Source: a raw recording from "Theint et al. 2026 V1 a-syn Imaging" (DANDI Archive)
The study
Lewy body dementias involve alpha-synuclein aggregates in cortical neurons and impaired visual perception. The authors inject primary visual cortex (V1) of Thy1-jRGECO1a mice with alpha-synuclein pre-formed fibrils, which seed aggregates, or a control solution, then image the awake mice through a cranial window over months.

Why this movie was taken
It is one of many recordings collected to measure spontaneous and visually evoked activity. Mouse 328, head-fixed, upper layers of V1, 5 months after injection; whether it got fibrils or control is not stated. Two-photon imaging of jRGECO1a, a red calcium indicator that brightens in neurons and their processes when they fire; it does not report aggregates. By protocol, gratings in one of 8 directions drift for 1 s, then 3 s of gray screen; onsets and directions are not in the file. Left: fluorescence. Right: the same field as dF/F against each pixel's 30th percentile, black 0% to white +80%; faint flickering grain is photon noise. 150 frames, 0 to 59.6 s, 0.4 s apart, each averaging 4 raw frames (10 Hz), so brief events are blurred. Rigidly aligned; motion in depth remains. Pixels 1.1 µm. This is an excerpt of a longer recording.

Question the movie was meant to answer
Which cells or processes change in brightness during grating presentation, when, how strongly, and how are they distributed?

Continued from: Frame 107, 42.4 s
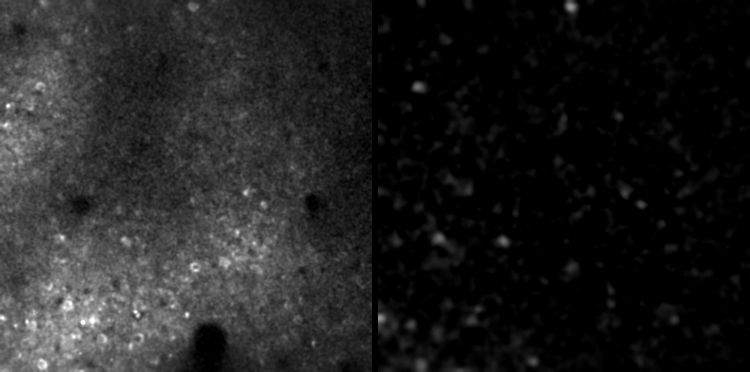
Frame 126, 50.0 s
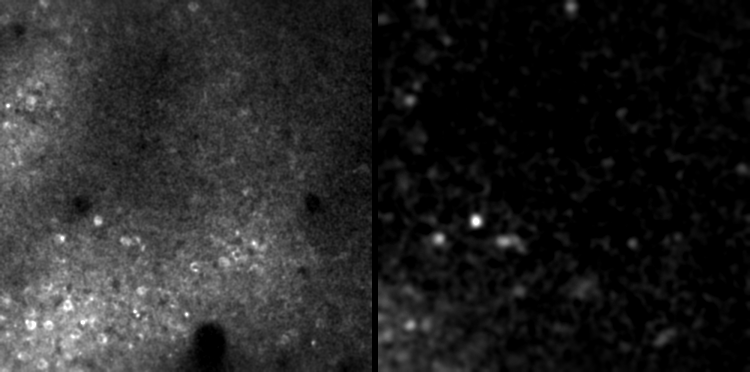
The field first falls almost blank, then sparse sets of neurons fire before the recurring cluster returns. At 42.8-43.2 s hardly any cell is raised, and the whole field is dimmer by about 5-18%, so a shared brightness drop deepens this silence. At 44.4 s a neuron in the edge patch and one low in the corner are very strong, with a short bright streak above the latter that may be a dendrite. The low-corner neuron then declines in steps, from the display limit at 44.8 s to about +55% at 45.2 s and +30% at 45.6 s, as expected when spiking wanes and calcium is cleared.

Around 46 s corner neuropil rises weakly but the recurring cell beside the small vessel-like spot barely responds, so not every cycle drives it; a non-preferred direction or a change in arousal are guesses. A different low-corner neuron is raised at 47.6 s and another reaches the display limit at 49.2 s.

By 50.0 s the recurring pair is raised again, on the 4 s rhythm, with a close neighbour of the side cell weaker. Low-corner neuropil, two somata and the edge cell seen at 42.4 s rise with them, so shared evoked input is likelier than a return to the same depth. The strongest neuron, nearest the vessel-like spot, lies about 45 µm from the recurring cell and is the one that accompanied it at 34.0 s.

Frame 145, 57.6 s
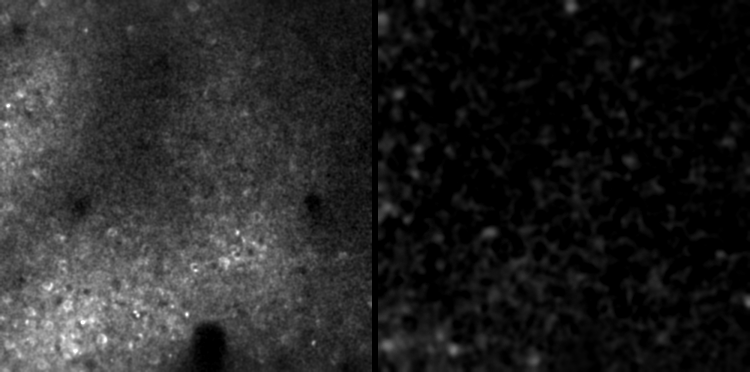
The local circuit alternates between near silence and sparse firing, and part of the 50.0 s group is recruited again. At 50.8-51.6 s almost nothing rises above baseline, including the neuropil, although corner rings remain in the raw fluorescence; a shared dimming of the field adds to this quiet. At 52.4 s a mostly different set responds: two corner neurons, one in the edge patch and others far apart. At 53.2 s a low-corner neuron reaches the display limit, over a diffuse brightening that ignores labelling density and is probably a shared offset.

By 53.6 s the side neuron of the recurring pair, beside the corner's small vessel-like spot, is very strong, where it was only moderate at 50.0 s. Its partner and the neuron nearest the spot follow at 54.0 s, both above +50%, while low-corner neuropil rises modestly. These three neurons therefore respond again 4 s after 50.0 s, with different strengths and slightly different timing, which fits renewed grating-evoked input to cells with different preferences.

Activity then falls to a few isolated cells at 55.2 s and nearly none at 56.4 s. At 57.6 s only weak scattered cells and diffuse low-corner neuropil reappear. The side neuron is not yet raised, but this cycle's response is only just due.

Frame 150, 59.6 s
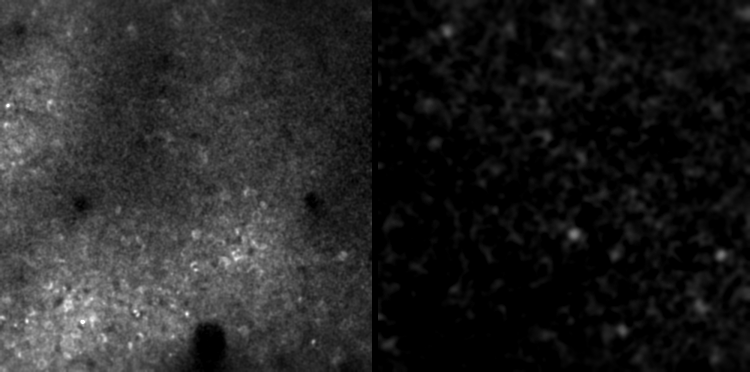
The local circuit stays sparsely active, without another broad rise. Corner neuropil is modestly raised from 57.6 to 58.8 s, when the 4 s rhythm predicts it, but the recurring pair beside the small vessel-like spot reaches only about +20%, so this cycle evokes a weak response. At 58.0 s a sparse-zone neuron that also fired at 10.0 s brightens, and a neuron in the densely labelled edge patch brightens and then fades stepwise through 58.8 s, consistent with a short burst and calcium clearance. A field-edge cell is the strongest at 58.4 s. A diffuse patch then also rises on the corner's upper border, with no single soma dominating. Local dendrites and axons sharing input could produce this, although it is largely gone by 59.2 s.

One neuron in the other dense patch is raised at 58.8 s, weaker at 59.2 s and raised again at 59.6 s, probably through repeated spiking. A neighbour rises only at 59.2 s, so adjacent cells again differ in timing. Another cell beyond the large vessel-like gap stays weakly raised through the last two frames.

By 59.6 s corner neuropil is dark while the sparse zone keeps a faint rise. The excerpt ends between responses. Its 4 s rhythm supports grating responses in some cells, but it cannot establish direction tuning or any effect of synuclein.

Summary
In upper-layer V1, spikes admit calcium that brightens jRGECO1a in neuronal somata and, more diffusely, in the surrounding mesh of dendrites and axons. Over 59.6 s, two kinds of activity mix. One repeats every 4 s, the length of the stimulus cycle: neuropil in the densely labelled low corner rises around 1.6-2.4 s and at each 4 s step after that, higher than just before in all 15 cycles, together with a scattered subset of somata. The clearest neuron, beside a small vessel-like spot, peaks at +46 to +76% in 12 of 15 cycles and is weak around 6, 46 and 58 s. The other kind is irregular: single neurons or small groups fire off the rhythm, such as a low-corner neuron climbing from 11.2 to 12.0 s, another bursting at 23.6 and 25.2 s, and a broad corner bout from 4.8 to 7.2 s. Near silence separates them (3.2-4.0, 10.8, 19.2-19.6, 32.4-32.8, 42.8-43.2, 50.8-51.6 and 56.4 s), deepened at times by a dimming of the whole field. Signals often vanish within one 0.4 s frame, as expected from a half-decay of 110-180 ms in these mice [PMC6181368], so rapid turnover does not require movement in depth. Vessel outlines and static tissue structure stay nearly constant.

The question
The movie answers much of this. Onsets are not in the file, but the 4 s rhythm puts them at roughly 1.2-1.6 s and every 4 s after. Of 150 bright sites, 38 vary with a 4 s period (chance about 1), and 25 of those peak 1.6-2.4 s into the cycle. Nearby periods give almost none, and neither do two black-screen recordings, while two other grating recordings do show it. Responsive somata are scattered: 8 of the 25 lie in the corner, others in the sparse zone and at the edges. Many cells reach the +80% display limit (40 of 150 frames contain clipped pixels), so the largest peaks cannot be measured; low-corner neuropil rises by about 4-31% and is generally weaker after the first 20 s. The diffuse sparse-zone brightenings, as at 1.2, 9.2 and 37.2 s, add similar light to dim and dense tissue and are probably stray light or another shared offset, not firing. Direction tuning cannot be read, and without the treatment or a comparison animal, no synuclein effect can be inferred.

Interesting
1. The neuron beside the small vessel-like spot responds in most cycles although direction should vary, so it may be broadly tuned or respond to stimulus onset. A neighbour about 45 µm away joins strongly only at 34.0, 50.0 and 54.0 s, as a more selective cell might. Confidence is high for the rhythm, low for the tuning. Align the full recording to stimulus times and directions and compare with blank trials.

2. Close neighbours fire at different times, as at 1.6-2.0 and 41.6-42.4 s. This could reflect intermingled tuning or local inhibition. I am fairly confident of the different timing, less so of the cause. Map tuning and pairwise correlations at full frame rate.

3. A few compact bright points persist from 0.0 to 59.6 s with nearly constant brightness, so they probably hold indicator that does not track spiking, perhaps in lysosomes, where jRGECO1a is known to accumulate [PMC4846379]. Confidence is moderate for stability, low for location. Stain for LAMP1 after imaging, and compare their number between fibril and control mice to ask whether pathology alters lysosomal handling.

